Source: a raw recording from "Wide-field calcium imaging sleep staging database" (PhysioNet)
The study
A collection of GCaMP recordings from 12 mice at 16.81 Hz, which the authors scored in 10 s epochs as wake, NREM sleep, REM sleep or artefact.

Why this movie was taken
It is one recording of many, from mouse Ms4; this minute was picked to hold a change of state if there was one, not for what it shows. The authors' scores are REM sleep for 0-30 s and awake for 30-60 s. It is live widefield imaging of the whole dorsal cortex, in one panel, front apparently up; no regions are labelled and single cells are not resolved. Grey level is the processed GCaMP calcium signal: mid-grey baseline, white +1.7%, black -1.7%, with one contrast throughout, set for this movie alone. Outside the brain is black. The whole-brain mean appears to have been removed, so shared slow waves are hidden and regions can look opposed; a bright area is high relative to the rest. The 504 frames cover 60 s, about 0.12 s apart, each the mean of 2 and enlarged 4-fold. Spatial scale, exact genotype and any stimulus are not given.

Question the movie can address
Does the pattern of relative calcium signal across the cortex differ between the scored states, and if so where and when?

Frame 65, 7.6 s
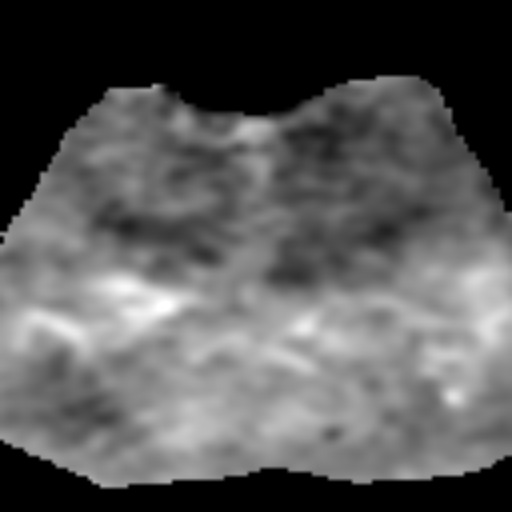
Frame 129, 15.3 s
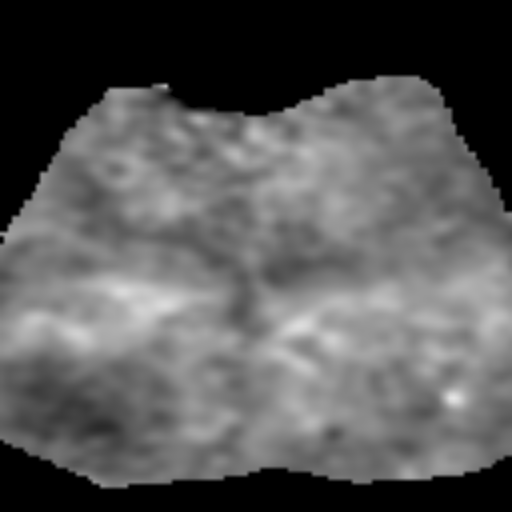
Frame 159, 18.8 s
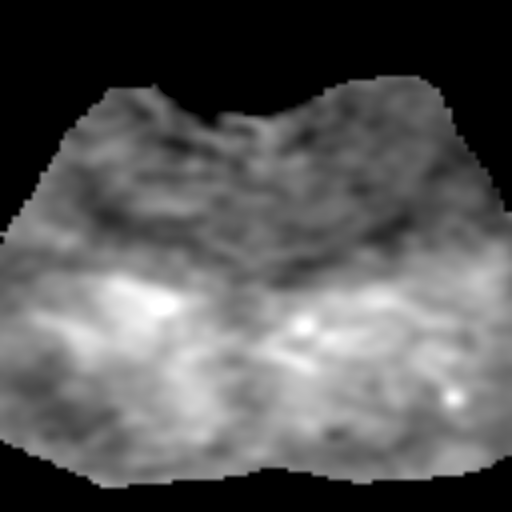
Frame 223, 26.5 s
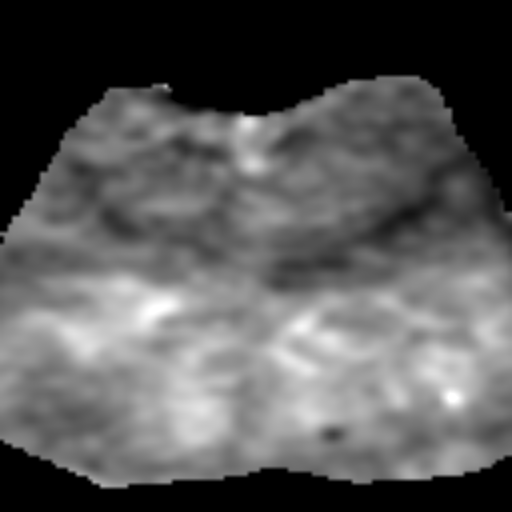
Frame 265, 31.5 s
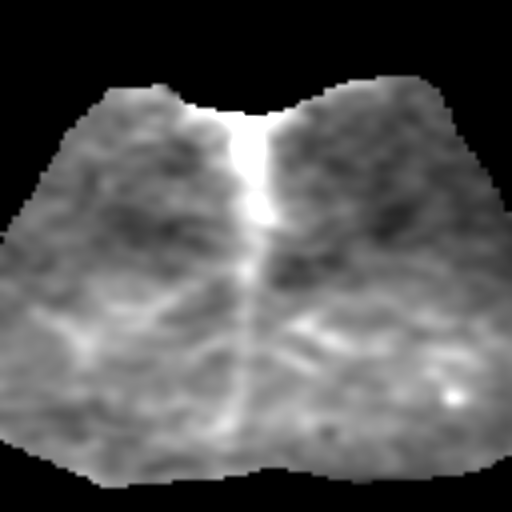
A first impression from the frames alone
A few-second frontal recovery within REM, followed by a posterior rebound. Seen: frontal cortex rises toward or slightly above the mean at 15.3-17.1 s while parietal patches remain active, then falls as paired medial posterior areas rise by 18.7 s. Brain margins look steady, and the notes find almost no landmark shift. Inference: this is the best candidate in the movie for a neuronal substate of REM, perhaps a tonic-phasic alternation or an aborted arousal, because movement explains it poorly. It resembles the waking change in the front but not in the back, so front and back seem partly separable.

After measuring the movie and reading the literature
A four-second frontal surge during REM sleep
Once, for about four seconds within 30 s scored as REM sleep, both frontal cortices (the right more than the left) brightened relative to the rest while posterior cortex dimmed, with no sign of movement; closely similar swings occur in the same mouse when scored awake, so this is not shown to be special to REM.

What cannot be tested comes first: there is no EEG, EMG, face or eye video, reflectance or signal before mean removal, so cause and sleep substate stay open.

In this REM period posterior and parietal cortex is bright and frontal cortex dark relative to the whole, as already published (PMC9653484). The first reader saw that pattern loosen briefly. It does, once. Between about 13.7 and 18.1 s both frontal cortices rise, the right by 0.64% and the left by 0.26%, while posterior-medial left cortex falls by about 0.5% and the right by 0.14%. The frontal changes are about three times the largest elsewhere in the REM windows compared; the left posterior dip about twice, the right barely larger. A swing of similar size in the other direction occurs at 28.2 s, near the awakening.

The posterior 'rebound' is mainly recovery from a dip the reader missed. Only right sensorimotor cortex clearly exceeds its level elsewhere in REM (0.91 vs 0.50). Peaks run from frontal at 15 s to sensorimotor at 18 s to posterior at 18.9 s, but lag analysis does not support a clean travelling wave.

Movement does not explain it. Motion is under about 0.1 pixel, and an index that jumps on waking is flat (0.129 before and during). Uniform removal of the brain mean cannot produce the 1.34% swing between right frontal and left posterior cortex. Pixelwise regression could alter it, particularly the posterior dip.

Is it a REM substate? The counts speak against that. The focal map recurs three times in other movies, all in wake in this same mouse, and in neither of the two other movies with REM. A looser front-up, back-down map appears in all five other movies and in every state. One awake event even repeats the peak order; two other matches do not. On a REM-to-wake scale the front moves nearly halfway to wake and the back only slightly, and no frame reverses. So front and back are partly separable, in degree.

Wang et al. report that the REM pattern fluctuates, is stronger in phasic than tonic REM and occasionally reverses. What this movie adds is the duration, asymmetry and peak order of one event.

The chief rival is uncorrected blood volume: the posterior midline sinus dims far beyond its range elsewhere (-0.31 vs 0.06), though mostly together with adjacent cortex. Aborted arousal is unlikely, because the midline dims here but brightens at awakening.

Verdict: one real, movement-free event; a new example of known front-back fluctuation, not shown to be specific to REM.

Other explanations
1. Residual local blood-volume change, about 20%. Seen, for: posterior midline sinus dims 0.31 against at most 0.06 elsewhere in REM, together with the frontal rise (lag -0.12 s, r -0.65); large blood-volume changes in sleep are known (PMC7758068 abstract). Against: most of the dip is shared by cortex beside the sinus (-0.27, -0.18); frontal foci are smooth, not vessel-shaped; no lag of about 1 s. Untested: no reflectance.

2. Distinct REM substate (tonic-phasic, or twitch-related), about 8%. For: posterior activation is lower in tonic REM in print. Against: n = 1; focal map recurs 3 times in wake and in 0 of 2 other REM movies.

3. Aborted arousal, about 7%. For: moves toward wake; brief midline-frontal brightening near 13.6 s. Against: movement index and 3.17 Hz frequency unchanged; midline then dims, whereas it brightens to +1.5 at awakening.

4. Processing or motion, about 5% as sole cause. Uniform mean subtraction cannot make the 1.34 regional swing. Pixelwise global regression could, if frontal gain changed, and cannot be tested here; it could readily create or enlarge the posterior dip even if the frontal rise is real.

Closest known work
NEAREST: PMC9653484 (Wang et al. 2022, Nat Commun), passages opened. Same: widefield calcium in head-fixed mice; motor cortex low and visual/retrosplenial high in REM; anterior-posterior organisation; the REM pattern waxes and wanes and is higher in phasic (more facial movement) than tonic REM; REM-like to opposite patterns 23:1 in REM, 1:3.2 in wake. Different: their component events last about 0.9 s (Gaussian sigma); passages read do not describe a 4 s right-dominant frontal rise. Left as new: only this duration, asymmetry and peak order, in one event. Figures not viewable; Fig. 5 caption and the text on Supplementary Fig. 12 suggest they plot this kind of fluctuation.

PMC13408869 (Takahashi et al. 2026, Commun Biol), passages opened. Same: front-back axis, wave direction variable within REM. Different: blood volume, not calcium; supports the haemodynamic rival.

PMC7758068 (Turner et al. 2020, eLife), not opened, abstract only: large blood-volume increases in NREM and REM.

PMC10602053 (preprint), not opened, abstract only: medial prefrontal neurons promote REM and regulate phasic events; no such map in the abstract.

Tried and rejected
- Whole-brain motion as cause: flat shift and high-pass indices.
- Change of the 3.17 Hz rhythm as an arousal sign: none; its origin is unverified and its wake estimates unstable, so a weak test.
- REM specificity: rejected.
- Raw map correlation as proof of a repeat: rejected, since a plain front-back gradient already correlates 0.85 with the event; gradient-removed correlation used.
- REM bump at 23.6 s (r 0.79, gradient-removed 0.46) as a repeat: just below threshold and lacking focal frontal spots.
- Ms8 REM at 52 s as a repeat of the focal map: rejected on second check (0.32).
- A clean front-to-back travelling wave: not supported, lags inconsistent.
- Uniform mean subtraction as sole cause: rejected; pixelwise regression not testable.

